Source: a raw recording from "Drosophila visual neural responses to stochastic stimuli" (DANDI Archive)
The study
The authors altered ion channel expression in single neuron types of the fly's motion-detection circuit and imaged the direction-selective T4 (light edges) and T5 (dark edges) cells, to ask how input timing sets speed tuning. T4 is excited by Mi1 and Tm3 and inhibited by Mi4 and CT1.

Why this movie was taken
It is one of many recordings, from controls and manipulated flies, made to compare T4/T5 responses. This is a living female with RNAi against the potassium channel slowpoke in Tm3; T4/T5 cells express GCaMP6f (brighter when calcium rises). Two-photon, optic lobe, 930 nm excitation. Left: fluorescence, fixed contrast. Right: dF/F against each pixel's 25th percentile in this clip, -67.3% (black) to +641.7% (white). 195 frames, 0 to 59.69 s, each averaging 4 raw frames (about 0.31 s); only raw frames 1-780 of 12762. Timing assumes 13 Hz (the series header says 3 Hz). Visual stimuli were used in the session, but what was shown during this clip is unknown. Apparently already motion-corrected: black margins and jumps are possible; 30 raw frames were moved back. Stripes or uniform flicker are probably stray stimulus light. Scale and orientation unknown; not chosen for content, may be uneventful.

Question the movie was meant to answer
Does T4/T5 calcium change during the clip, and if so where, when and how strongly?

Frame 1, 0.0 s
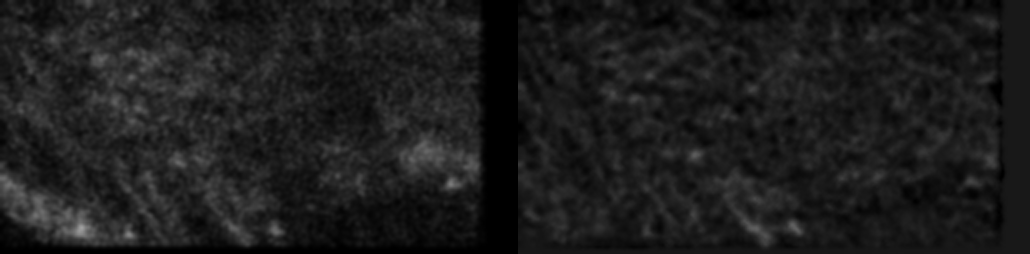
T4 and T5 cells are the fly's first strongly direction-selective neurons. T4 dendrites in the medulla compare light-edge signals from neighbouring points in space, with Mi1 and Tm3 exciting them and Mi4 and CT1 inhibiting them. T5 does the equivalent for dark edges in the lobula, and both send axons to the lobula plate. Direction and speed preference depend on when each input arrives. Slowpoke is a calcium-activated potassium channel that helps repolarise neurons, so knocking it down in Tm3 should alter the time course of one T4 input. GCaMP6f reports the consequence in T4/T5, not in Tm3 itself, and T5 lies outside Tm3's direct route to T4.

At the start, the T4/T5 population is mostly quiet. Diffuse neuropil, thin parallel neurites and two brighter patches at the margins carry the fluorescence, but brightness there also reflects how much indicator and membrane is present. In dF/F most of the tissue sits near its own baseline with grainy noise, including the enlarged neuropil. A slender process and a spot beside it near the lower edge are modestly elevated, which could be local calcium or slight tissue displacement. Which neuropil each patch belongs to cannot be settled from this frame.

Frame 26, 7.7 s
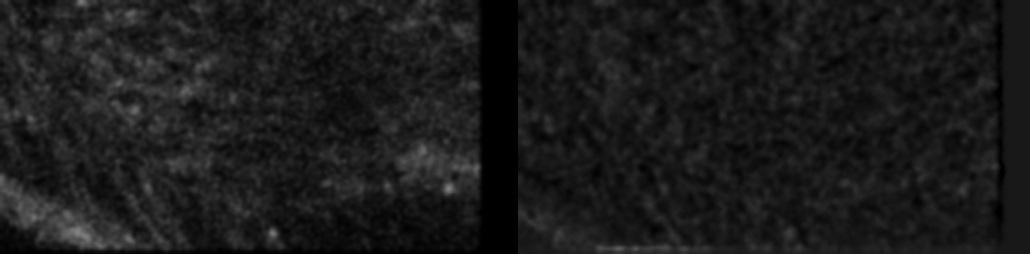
The T4/T5 population settles to a quiet state after a weak, diffuse elevation in the first seconds. With the background removed, the neuropil near the parallel neurites rises about 15% in the first 1.2 s, then falls to roughly a fifth below that peak by 4 s, and the dim middle of the field falls by about a third. Switching on the scanning laser or display can excite fly visual neurons, so this may be a decaying onset response, though early bleaching or a small depth change could contribute. The bright marginal neuropil shows no comparable rise and fall.

The slender process and the parallel neurites lose their early elevation over the same seconds, while the neurites, the patch across the field and its spot stay close to where they were. A gradual fade in place fits calcium returning to baseline at least as well as a displaced neurite leaving the plane. From about 4 s no neuropil shows a rise that lasts or spreads. In other recordings these cells respond weakly to static or uniform scenes and strongly to edges moving in their preferred direction, so the silence probably means little effective motion. It says nothing about the Tm3 knockdown.

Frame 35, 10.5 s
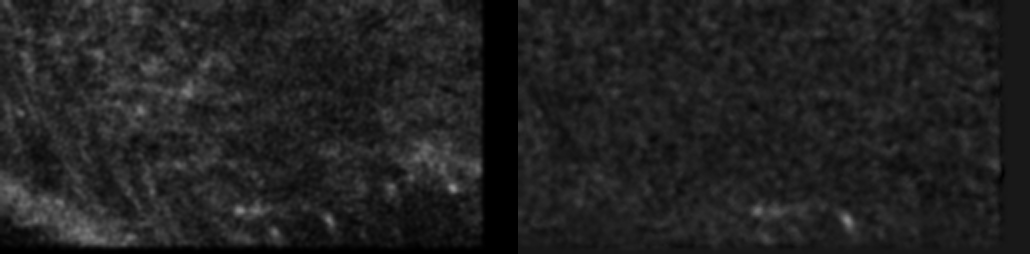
The T4/T5 population is probably beginning to respond to a moving edge of light. From about 8.6 s the background rises everywhere by the same amount, including tissue with almost no labelled neurites. That is best explained by stray light from a display growing brighter, and four other flies of this study, including two controls, show a similar ramp at nearly the same time.

Two small structures near the lower edge then light up by 10.5 s, reaching about 2.5 times above their baseline: a beaded stretch of process and a short, slanted piece of neurite. The parallel neurites, the marginal neuropil and the patch across the field stay within a small shift of their usual places, so a calcium transient confined to a few neurites is likelier than displacement. T4 dendrites compare light-edge signals from neighbouring points, and the optic lobe is retinotopic (PMC5582866), so an edge entering the visual field should first excite a small group of cells at one side of the map. The rest of the population is still near its own baseline.

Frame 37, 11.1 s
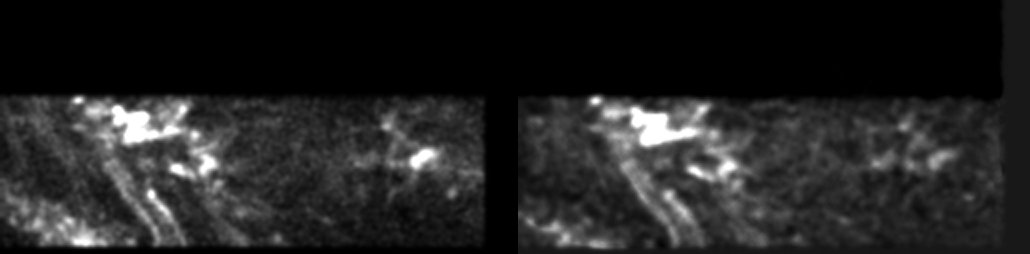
T4/T5 cells are now responding strongly, and the activity is spreading across the tissue. Thick parallel processes and a bright pair of spots light up by 10.8 s near where the first neurites fired. By 11.1 s these are joined or replaced by a forked process and a very bright branched cluster further up, while the first slanted piece dims. Each group brightens and fades where it lies, and the front of activity advances away from the lower edge. That is what a light edge sweeping over the eye should do to a retinotopic array: each cell fires as the edge crosses its receptive field, then falls silent. Since the background is also rising, these are probably mostly T4 responses.

The empty band is tissue lost when these frames were realigned, not silent cells. After realignment the marginal neuropil, neurites and patch sit close to their usual places, so the large jump may come from registration thrown off by the bright new pattern, although a brief real lurch cannot be excluded. The marginal neuropil has begun to brighten too, and the patch across the field has a bright branch of its own.

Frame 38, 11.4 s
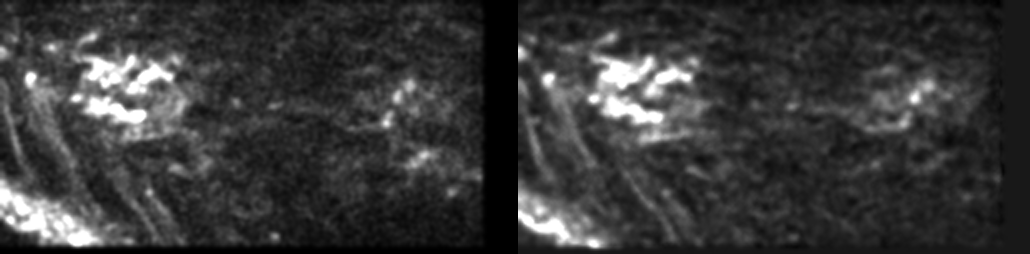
Calcium activity continues to sweep through the T4/T5 population and reaches the marginal neuropil. The brightest terminals or arbors are now separate beaded clumps further from the lower edge, at five to six times above baseline in dF/F. Their outlines differ from 0.3 s ago mainly because other cells are active, while the static anatomy holds its place. GCaMP6f lets the earlier cells fade within a few tenths of a second, so the paired processes and small spots remain as dimming copies behind the front.

The marginal neuropil rises to about four times its resting fluorescence without changing position. Denser tissue drifting into the plane is an unlikely cause, because its outline and the nearby parallel neurites match the usual view. It may hold the dendrites or terminals of the same cells, but its identity cannot be settled here.

The middle of the field changes little, and a second, smaller group of neurites is active across it. So the response is local and ordered in space rather than a general excitation, as expected when only the cells at one position in the visual map see the edge.

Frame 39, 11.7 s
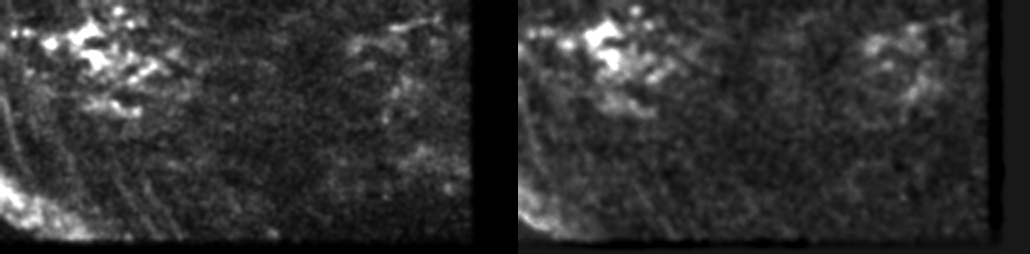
The wave of T4/T5 activity has moved on toward the upper edge. The lower clump keeps its outline while dimming strongly, which is what GCaMP6f should show once the edge has left those cells' receptive fields. The upper clumps are brightest now, with a new piece nearer the edge, because the next cells in the map are being excited.

The marginal neuropil falls by about a third from its peak while keeping its shape, so it follows the same rise and fall in place. The parallel neurites show weakly in dF/F and clearly in raw fluorescence, still in their usual positions.

Across the field, the active group has also advanced, with a new thin process further up while the familiar patch below is unchanged. The two groups move in step although they are far apart, which suggests two regions mapping the same strip of visual space. They could be different layers or neuropils of the optic lobe. The tissue between them stays near baseline, so this remains a travelling local response rather than population-wide drive.

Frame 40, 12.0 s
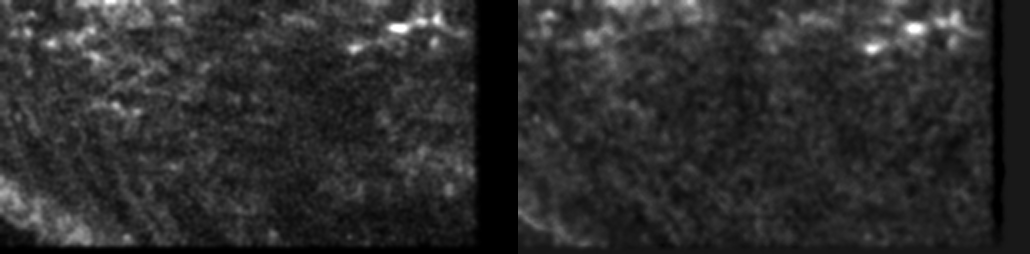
The wave of T4/T5 activity is leaving the imaged tissue at the upper edge. The clumps that were brightest at 11.7 s fade where they lie, leaving small spots at the lower clump, and new bright pieces are cut off by the border. The marginal neuropil has lost about three quarters of its peak excess in 0.6 s, again without moving. Loss in several clumps at once needs no displacement, since each was lit only while the edge crossed its part of the visual field.

Across the field, the thin process seen at 11.7 s is now a string of bright beads, perhaps boutons or varicosities, as calcium there reaches its peak. It lies level with the activity on the near side, so both groups are still being driven by the same strip of the scene.

From the first neurites at the lower edge to these, the sweep has taken about 1.5 s. Most tissue behind the front is back near its own level, apart from a uniform background that has stayed higher since the ramp, as if the display were now lit.

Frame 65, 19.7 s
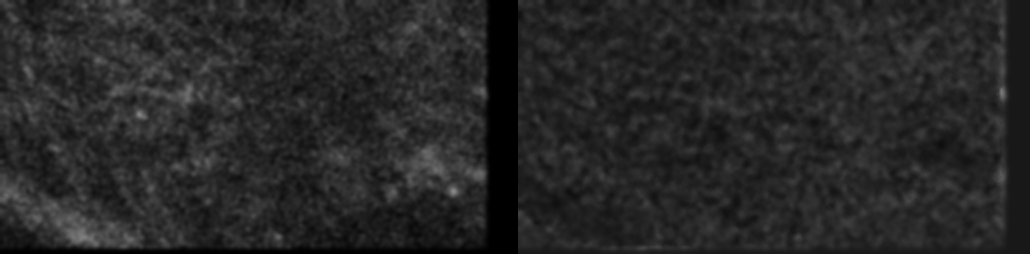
The T4/T5 population falls quiet once the wave has passed. The last beads at the upper edge are gone by about 12.9 s, and the marginal neuropil is back at its resting level at about the same time, which is a plausible GCaMP6f decay after a brief calcium rise. The parallel neurites, the marginal neuropil and the patch across the field were present throughout the sweep, so their clear view now is not evidence of a brain returning from elsewhere.

The background stays raised by the same amount in labelled and almost unlabelled tissue, lifting dF/F by roughly 40% everywhere. That is probably steady stray light from a bright display, not sustained calcium. A uniformly bright screen contains no motion, so silence in T4 and T5 is expected.

Small real movements do occur here. At 14.5 s, and more weakly around 16.6–17.2 s, the parallel neurites appear in dF/F as alternating light and dark stripes, and all landmarks shift sideways together by a few micrometres at most or less than a neurite bundle's width. Movement in this tissue thus looks different from the bright sequence at 10.5–12.3 s.

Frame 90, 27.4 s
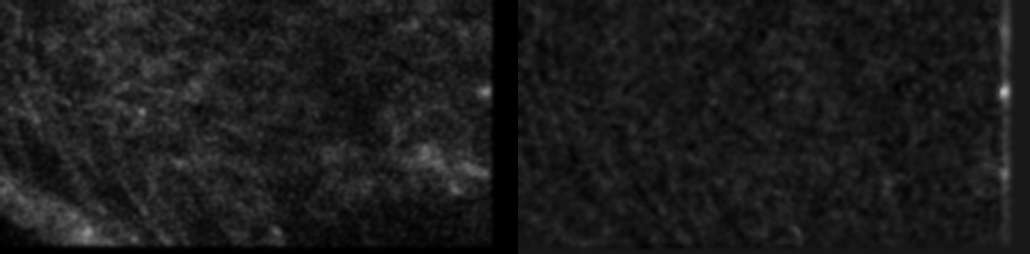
The T4/T5 cells show a second travelling calcium response, probably to a dark edge. The uniform background starts to ebb at about 20.6 s and is back at its low level by 26 s, as if a dark edge were crossing the bright display. During that fall, two short neurite segments and a streak of neuropil near the lower edge light up at 22.8 s. Beads and a forked process follow at 23.1 s, the neuropil beside the parallel neurites at 23.4–23.7 s, and branches at the upper edge at 24.0 s. By 24.9 s only a weak remnant is left in the outermost neurites. The pattern changes every 0.3 s because different cells take their turn, while the landmarks stay in place.

T5 cells respond to brightness decrements (PMC5582866), so they are the likeliest source. The front travels in the same direction as it did near 11 s, with weaker dF/F, about 40% of the earlier peak. The marginal neuropil also rises by about 40% in place at 23.7 s.

The weaker signal could reflect which cells lie in this plane as much as a real difference between the pathways, so it cannot be linked to the Tm3 knockdown.

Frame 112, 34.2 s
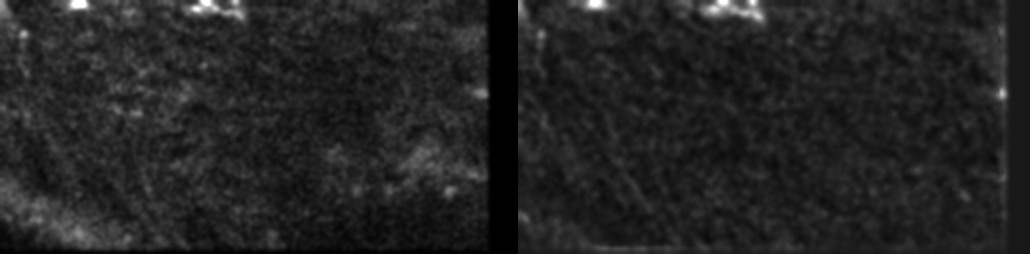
The T4/T5 population is quiet until about 33 s, apart from faint, brief glows near 30.5 s in the neuropil across the field and near the lower edge. The background is low and steady, which fits a dark, still display.

From 33 s a new response builds. The uniform background starts to climb, and the marginal neuropil rises by about 35% in place between 32.9 and 33.5 s, before anything else. It may contain cells or processes whose receptive fields meet the stimulus first. One parallel neurite also sharpens in dF/F at 33.2 s, although a small shift could add to that.

By 34.2 s very bright structures have appeared at the upper edge, with a faint beaded process near the outer parallel neurites. The landmarks below are unchanged, so calcium entering terminals or arbors there is likelier than movement. A rising background with activity confined to one side of the map again suggests a light edge, and therefore mostly T4 cells. This time the first cells to fire lie at the upper edge, where the two earlier waves left the tissue, so the edge is probably moving in the opposite direction.

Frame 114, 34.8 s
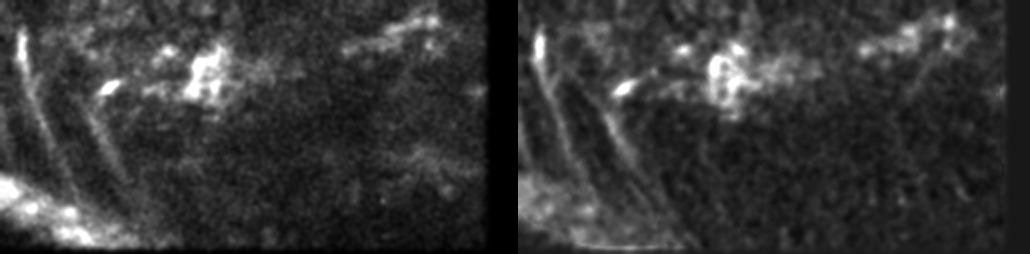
Calcium activity is now sweeping through the T4/T5 population from the upper edge inward. Separate beads and loops below that edge light up at 34.5 s. By 34.8 s they have given way to a large bright cluster with dark gaps, and two thick processes running toward the marginal neuropil are active. The gaps are probably spaces within an arbor or unlabelled tissue between terminals. As before, the picture is redrawn because neighbouring cells fire one after another.

The lower anatomy supports this. The patch across the field and the parallel neurites match their resting appearance while the bright structures change completely, which a shift in depth would not allow. A second active strip lies across the field at a similar level and keeps pace, as it did near 11 s.

The marginal neuropil rises nearly threefold in place. It joins in while the front is still some distance away, so it cannot belong to the same simple map as the clusters, and probably receives axons or dendrites from several positions. The interior ahead of the front is still quiet.

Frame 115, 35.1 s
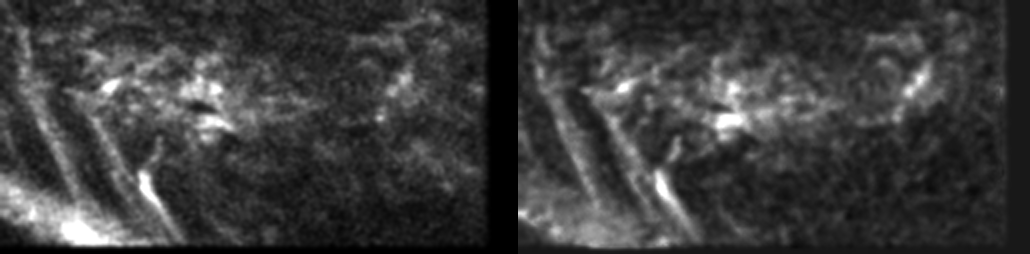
The T4/T5 response is near its broadest as the front moves further into the tissue. The cluster with dark gaps fades within 0.3 s and a compact bright piece lights up lower down inside a wider, dimmer mesh, so the next cells in the map are firing while the previous ones lose their calcium. The two thick processes and the bright spot beside one of them keep their places, which again shows that the plane has not moved.

A short, bright process with a faint fork switches on near the marginal neuropil. A forked neurite of similar shape was active in the same place at 11.1 and 23.1 s, so the same branch, or close neighbours, appears to be recruited on each pass. Across the field, activity has advanced into loops and beads above the patch, which is itself still at rest.

The marginal neuropil stays at about three times its resting level. The middle of the field, usually dark and silent, now rises by roughly 115% over the local background, so the active strip spans most of the field. It is still a strip, with quiet tissue ahead of it.

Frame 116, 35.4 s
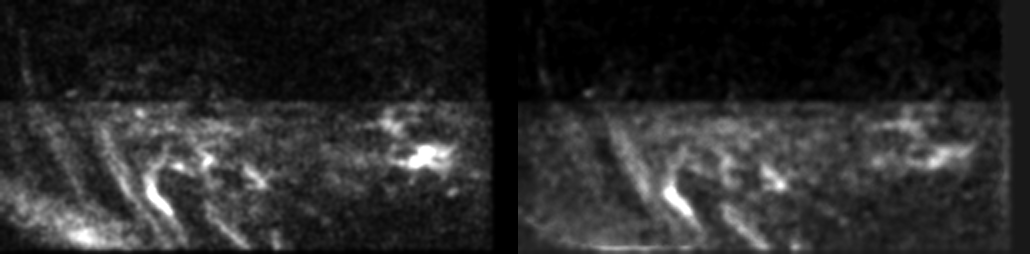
The wave of T4/T5 activity reaches the lower part of the tissue. The short process near the marginal neuropil stays bright in place, and its fork fills in as a curved branch leading to beads, as calcium spreads through, or the edge reaches, more of the same arbor. The compact bright piece has faded and new slanted beads and processes are active nearby.

Across the field, the familiar patch itself now lights up, rising more than threefold within 0.3 s. It keeps its usual position and had been at rest throughout the earlier part of the sweep. This is one of the clearest single transients in the clip, since the same resting structure can be followed into its response.

The upper two-fifths of the field is partly blank because some of the averaged raw frames were realigned and lost that strip, so dimming there is not falling calcium. The visible landmarks sit where they should, and the realignment may have been needed because the bright pattern misled the original registration. The marginal neuropil falls by about 40%, in line with activity having moved past its cells.

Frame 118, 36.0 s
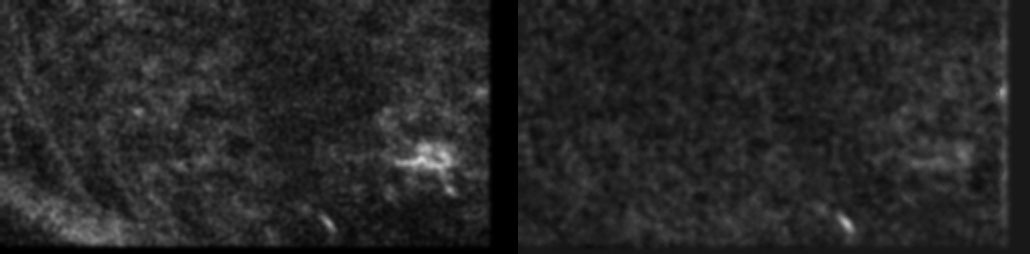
The third wave of T4/T5 activity is ending at the lower edge. At 35.7 s the patch across the field peaks and a curved process near the lower edge lights up, while the forked process dims. This curved process lies where a slanted neurite fired at 10.5–10.8 s, at the start of the first light-edge wave. It was then among the first to fire and is now among the last, as a retinotopic array should behave when the edge travels the other way.

By 36.0 s the patch has lost about two thirds of its excess while keeping its branched outline, and the curved piece is still bright. Both fit GCaMP6f decaying in cells that have just fired. The forked process, the beads and the marginal neuropil are back near rest, and the blank strip has closed on familiar anatomy.

The whole field keeps a raised, even background, again probably stray light from a bright display. From the first cells at the upper edge, the sweep has taken about 1.8 s, slightly longer than the first.

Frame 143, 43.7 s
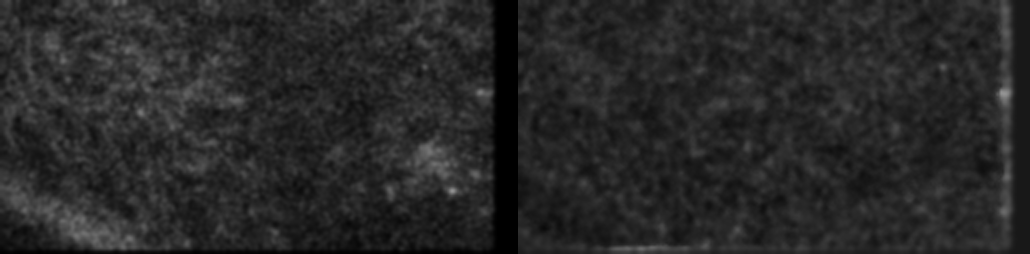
The last T4/T5 calcium signals decay within about a second, and the population then stays quiet. The slanted piece of the curved process fades in place, still bright at 36.3 s, dim at 36.6 s and back at rest by 37 s. The patch across the field loses half of its remaining excess in about 0.3–0.5 s and is near its usual level by 37.5 s, as its sharp branches blend back into a diffuse glow with a small spot below. That time course is typical of GCaMP6f after a brief calcium rise, and both structures stay where they were, so no slow mechanical relaxation is needed.

For the rest of the interval the background remains raised by the same amount in dark and labelled tissue, as it did at 13–20 s after the first light-edge wave. A bright but unmoving display would produce this. The marginal neuropil and parallel neurites show no change beyond the even offset, so T4 and T5 are not responding to steady light itself, in keeping with their sensitivity to motion.

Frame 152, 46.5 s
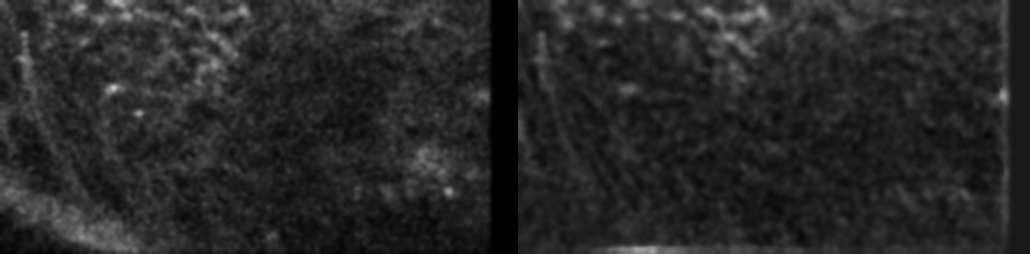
A fourth wave is entering the T4/T5 population, probably a dark edge this time. The uniform background starts to fall at about 44.9 s, as it did before the response near 23 s. At 45.8 s a bright bead appears at the upper edge. By 46.2 s beads line that edge and the outermost parallel neurite lights up, and 0.3 s later a branched, looping chain of terminals or arbors is active further into the field. T5 cells, which signal moving dark edges, are the likeliest source.

The landmarks keep their places, including the patch and small spot across the field, so movement through depth is not needed. The wave enters at the upper edge, as the light-edge wave near 34 s did, so this edge probably moves in that direction too.

The signal is weaker than in the light-edge waves, as it also was at 23 s. The marginal neuropil is rising only modestly, by about 30% in place. The interior has not yet responded, which is expected for an edge that has reached only one side of the map.

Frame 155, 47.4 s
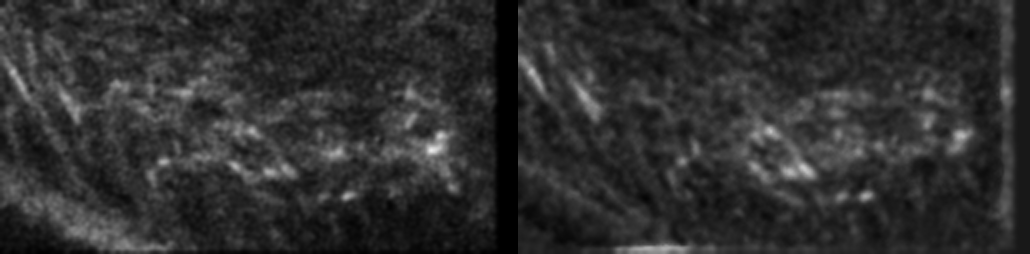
T4/T5 activity sweeps inward from the upper edge, lighting successive terminals or arbors. The beaded band spans the field at 46.8 s, lies in patches deeper in at 47.1 s and lower still at 47.4 s, when the patch across the field begins to respond. Behind the front the tissue returns to rest. The outlines change every 0.3 s because the active cells change, while the small shift of all landmarks together at 47.4 s is slight compared with the distance the band has covered.

The middle of the field, silent in most views, rises by about 120% over its surroundings at 47.1 s. The forked process near the marginal neuropil also fires at 47.1 s, in the place where one was active at 11, 23 and 35 s. Waves of probable light and dark edges both recruit that spot, so it may hold closely apposed T4 and T5 neurites, or cells that are not strictly selective for polarity.

The marginal neuropil peaks near 46.8 s at roughly a third above its recent level, then falls. The whole response is weaker than the light-edge waves, at about half their dF/F.

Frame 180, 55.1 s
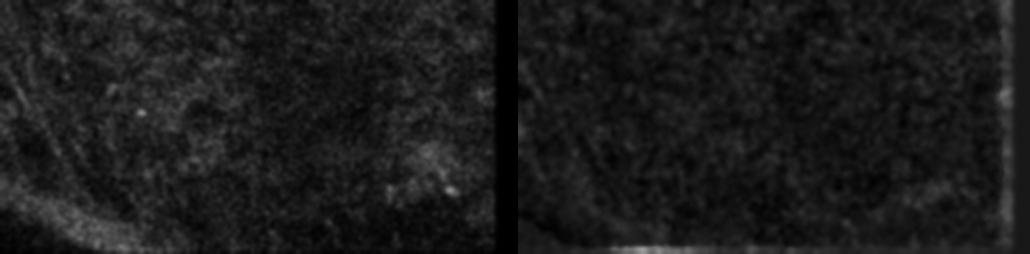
The dark-edge response leaves the tissue at its lower part, and the T4/T5 population falls quiet by about 49.5 s. A dimmer beaded line and the patch across the field are still active at 47.7–48.3 s and then fade where they lie. A segment of the outer parallel neurites peaks at 47.7 s, loses more than half of its excess within 0.3 s and reaches rest near 49 s, and the patch decays over about a second after 48 s. Such fading in place fits GCaMP6f following brief calcium rises, rather than a brain settling back.

The uniform background falls to its low level by about 50 s and stays there, so the display is probably dark and still. Through the following seconds only faint raised lines in the neurites around 52.6–53.8 s and a weak glow in the patch at 55.1 s stand out, both too small to separate from slight shifts.

Resting fluorescence in the marginal neuropil is now about a fifth lower than in the early seconds, without any change in shape. Bleaching or a slow drift in depth would explain that better than falling calcium.

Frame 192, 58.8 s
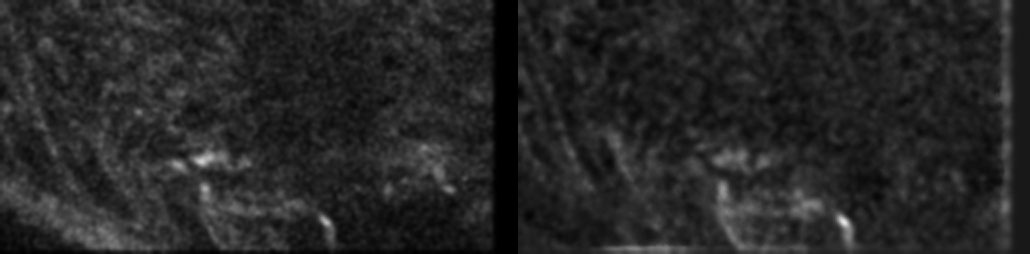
A fifth T4/T5 response is beginning, probably to another light edge. The uniform background rises from about 57 s, and the marginal neuropil brightens by about a third in place at 57.2–57.5 s, then partly falls again. The same small early rise preceded the wave at 34 s, so this neuropil seems to be reached by the stimulus first.

At 58.5 s a slanted neurite near the lower edge switches on, and by 58.8 s clumps and two curved processes joined by a fainter mesh are active there. These neurites lie where some were lit at 10.8 and 35.7 s, during the two earlier light-edge waves, and the landmarks match the resting view. Recruitment of the same neurites is therefore likelier than movement to a new depth. They were quiet in both dark-edge waves, as expected of T4 cells.

The responses begin near 10.5, 22.5, 34, 46 and 58.5 s, about every 12 s, and each coincides with a rise or fall of the background. Other flies from this study, including controls, respond at the same times, so a repeating stimulus sets this rhythm, not muscle contraction or the fly's own behaviour.

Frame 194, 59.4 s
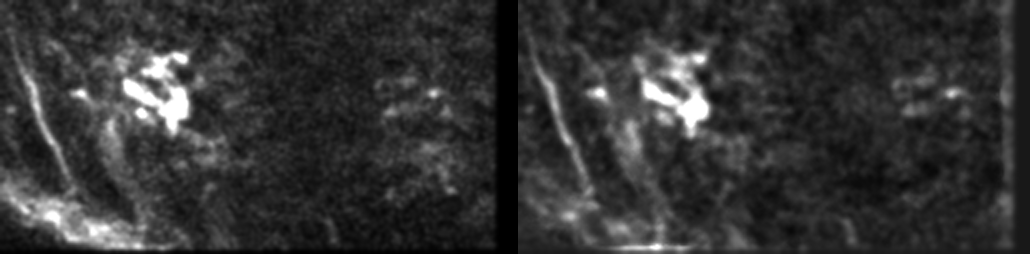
T4/T5 activity is sweeping up from the lower edge. The curved processes active at 58.8 s fade by 59.1 s, when a beaded chain lights up further in. By 59.4 s the lower part of that chain is nearly gone and a compact, intensely bright cluster with a dark gap is active beyond it. Each group fades where it lies as the next takes over, so a light edge is probably crossing successive receptive fields.

The travel direction matches the waves near 11 and 23 s and is opposite to those near 35 and 47 s. T4 and T5 each come in four subtypes with different preferred directions, ending in separate lobula plate layers (PMC5582866). An opposite edge should therefore favour different cells, and the clusters lit now resemble those near 11 s more than those near 35 s.

The marginal neuropil rises about threefold in place and the thick neurite beside it is strongly active. Across the field, new segments fire above the patch, whose spots stay put. The middle of the field is quiet on this pass.

